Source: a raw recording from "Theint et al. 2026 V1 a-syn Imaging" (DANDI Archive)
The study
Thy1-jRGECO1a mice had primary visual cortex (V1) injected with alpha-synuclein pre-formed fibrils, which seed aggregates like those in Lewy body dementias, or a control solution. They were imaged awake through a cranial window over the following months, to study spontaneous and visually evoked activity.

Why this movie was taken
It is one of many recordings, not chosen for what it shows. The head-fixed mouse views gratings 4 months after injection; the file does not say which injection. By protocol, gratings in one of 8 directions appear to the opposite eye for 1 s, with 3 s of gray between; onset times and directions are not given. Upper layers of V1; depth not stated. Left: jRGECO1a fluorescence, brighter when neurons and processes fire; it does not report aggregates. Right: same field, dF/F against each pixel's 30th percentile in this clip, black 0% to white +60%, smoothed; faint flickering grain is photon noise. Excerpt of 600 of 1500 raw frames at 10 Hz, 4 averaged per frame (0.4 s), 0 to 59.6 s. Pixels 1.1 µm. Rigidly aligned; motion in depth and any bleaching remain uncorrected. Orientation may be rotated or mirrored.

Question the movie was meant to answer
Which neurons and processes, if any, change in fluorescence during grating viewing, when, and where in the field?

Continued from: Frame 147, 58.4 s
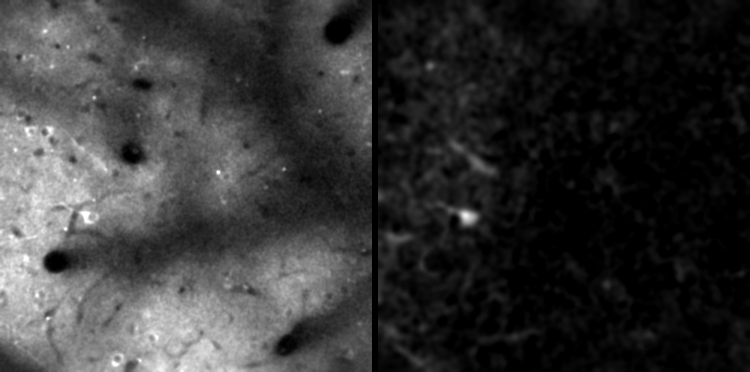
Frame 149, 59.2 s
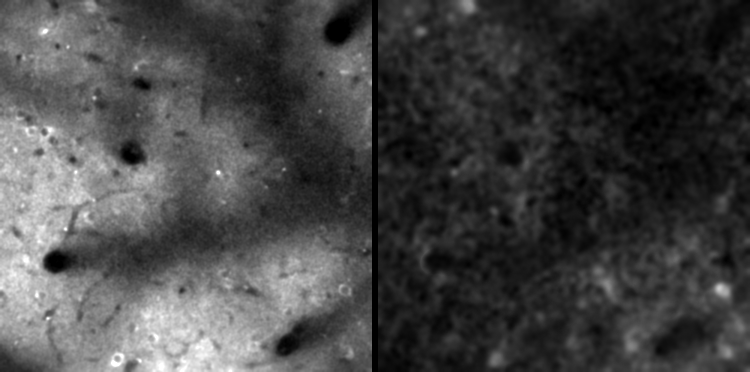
V1's activity moves from separate structures on one side to a wider neuropil rise that is strongest around the elongated corner vessel. The neuropil lifts across much of the field by 58.8 s and further at 59.2 s, again on the 4 s beat. Several lumens stay dark, and the regular spacing makes grating-evoked input the likeliest drive, although stimulus onsets are not given.

The soma beside the branching capillary falls from about 42% to 17% at 58.8 s and 11% at 59.2 s, now little above the raised neuropil, while its faint ring remains in raw fluorescence. That is the decay expected of a short burst. The straight process persists to 58.8 s before vanishing, so the two did not share one schedule throughout.

Near the corner vessel, a compact soma brightens at 58.8 s and reaches about 37% at 59.2 s, as a ring-shaped cell body stands out there in raw fluorescence. A bright ring around a dark nucleus is how a firing neuron should look with this indicator, so it probably fired with the neuropil. The neuron at the far edge is raised in both frames, as in most earlier beats.

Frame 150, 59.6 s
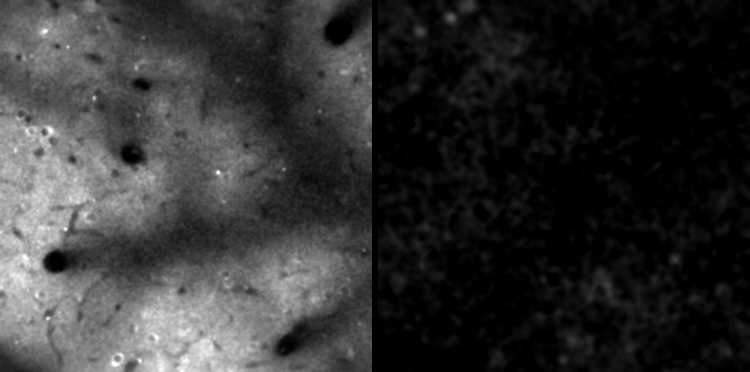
V1 falls back towards baseline as the excerpt ends. The neuropil rise, including its stronger part around the elongated corner vessel, ends within 0.4 s, leaving faint patches. This is how most of the earlier large rises ended, and it fits a shared input that stops and calcium that clears quickly; the branching capillary keeps its outline. The compact soma near the corner vessel drops from about 37% to 6%, steep but possible for a brief burst, though its single appearance leaves it less certain. The far-edge neuron also dims, while a small neighbour is newly raised.

Over the minute, the neuropil brightened once in each of fifteen successive 4 s cycles, at the same phase, with smaller irregular rises between. Small groups of neurons fired in turn, some with the beat and some apart from it. Gratings are the likeliest source of the beat, but arousal or small movements locked to the stimulus could add to it. Which direction drove which cell, and any effect of the injection, remain undetermined.

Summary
Excitatory pyramidal neurons in upper V1 brighten jRGECO1a when spiking lets calcium in, and their dendrites and axons form the neuropil signal. Over the minute the neuropil rose together every 4 s, in all fifteen cycles, around 3, 7, 11, 15 s and so on to 59 s. Each rise lifted raw fluorescence by about 4 to 11%, was highest for about 0.8 s and usually ended within a frame or two. This beat explains about half of the field's variation; smaller rises (for example 5.6, 28.8, 37.6 and 48.8 s) fell between.

Against this, activity of single neurons was sparse. Somata rose for 0.4 to 2 s and many decayed smoothly, as at 0.0 to 0.8, 11.6 to 12.4 and 46.0 to 47.2 s. In other Thy1-jRGECO1a mice the signal halves in 0.11 to 0.18 s (PMC6181368), so a loss within one 0.4 s frame is compatible with calcium clearance.

Cells often merged with the neuropil when quiet. Capillaries, vessels and fixed bright puncta kept their position and contrast, so large depth movement did not make these events; small shifts remain possible.

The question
The movie answers much of this. The neuropil changes across the whole field at the gratings' 4 s interval, in places most around the elongated corner vessel. The same period appears in other grating recordings, one from this mouse, but not in a recording without gratings from another mouse. Visual drive is therefore likely, as neuropil elsewhere in mouse V1 responds reliably to gratings (PMC5519560).

Neurons that follow the beat include one at the field's edge, active in most cycles, and a triangular cell beside the opposite penetrating vessel, active in some. Others fire on their own schedule: the edge site near the elongated vessel (6.4, 10.4 s), the corner soma (41.2, 46.0 s) and the triangular soma between the lower vessels (0.0, 11.6, 22.0, 29.2, 51.6 s).

It does not show the delay after onset or which direction drove which cell, because neither is given. Arousal or movement locked to the stimulus could contribute, and any effect of the injection cannot be read.

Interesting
1. The triangular cell beside the opposite vessel responds at about 3.2, 7.2, 19.2, 23.2, 35.2, 51.2 and 55.2 s and is quiet in most other beats, a pattern that recurs after 16 and 32 s. If the eight directions ran in a fixed 45 degree sequence, 16 s would bring back the same orientation. Low to moderate confidence, because it also fires off the beat, misses one predicted response near 39 s, and the order is unknown. Align it to the stimulus log and compute tuning.

2. The edge site near the elongated vessel fires strongly before 12 s, then weakly at intervals near multiples of 4 s, about 1.5 to 2.5 s after a neuropil peak. It could prefer grating offset, or fire spontaneously; its locking over the whole clip is not significant. Low confidence. Average it around onsets and offsets.

3. Neuropil rises vary several-fold between cycles. Direction, arousal or running could set their size. Low confidence on which. Record running and pupil size, and compare repeats of one direction.

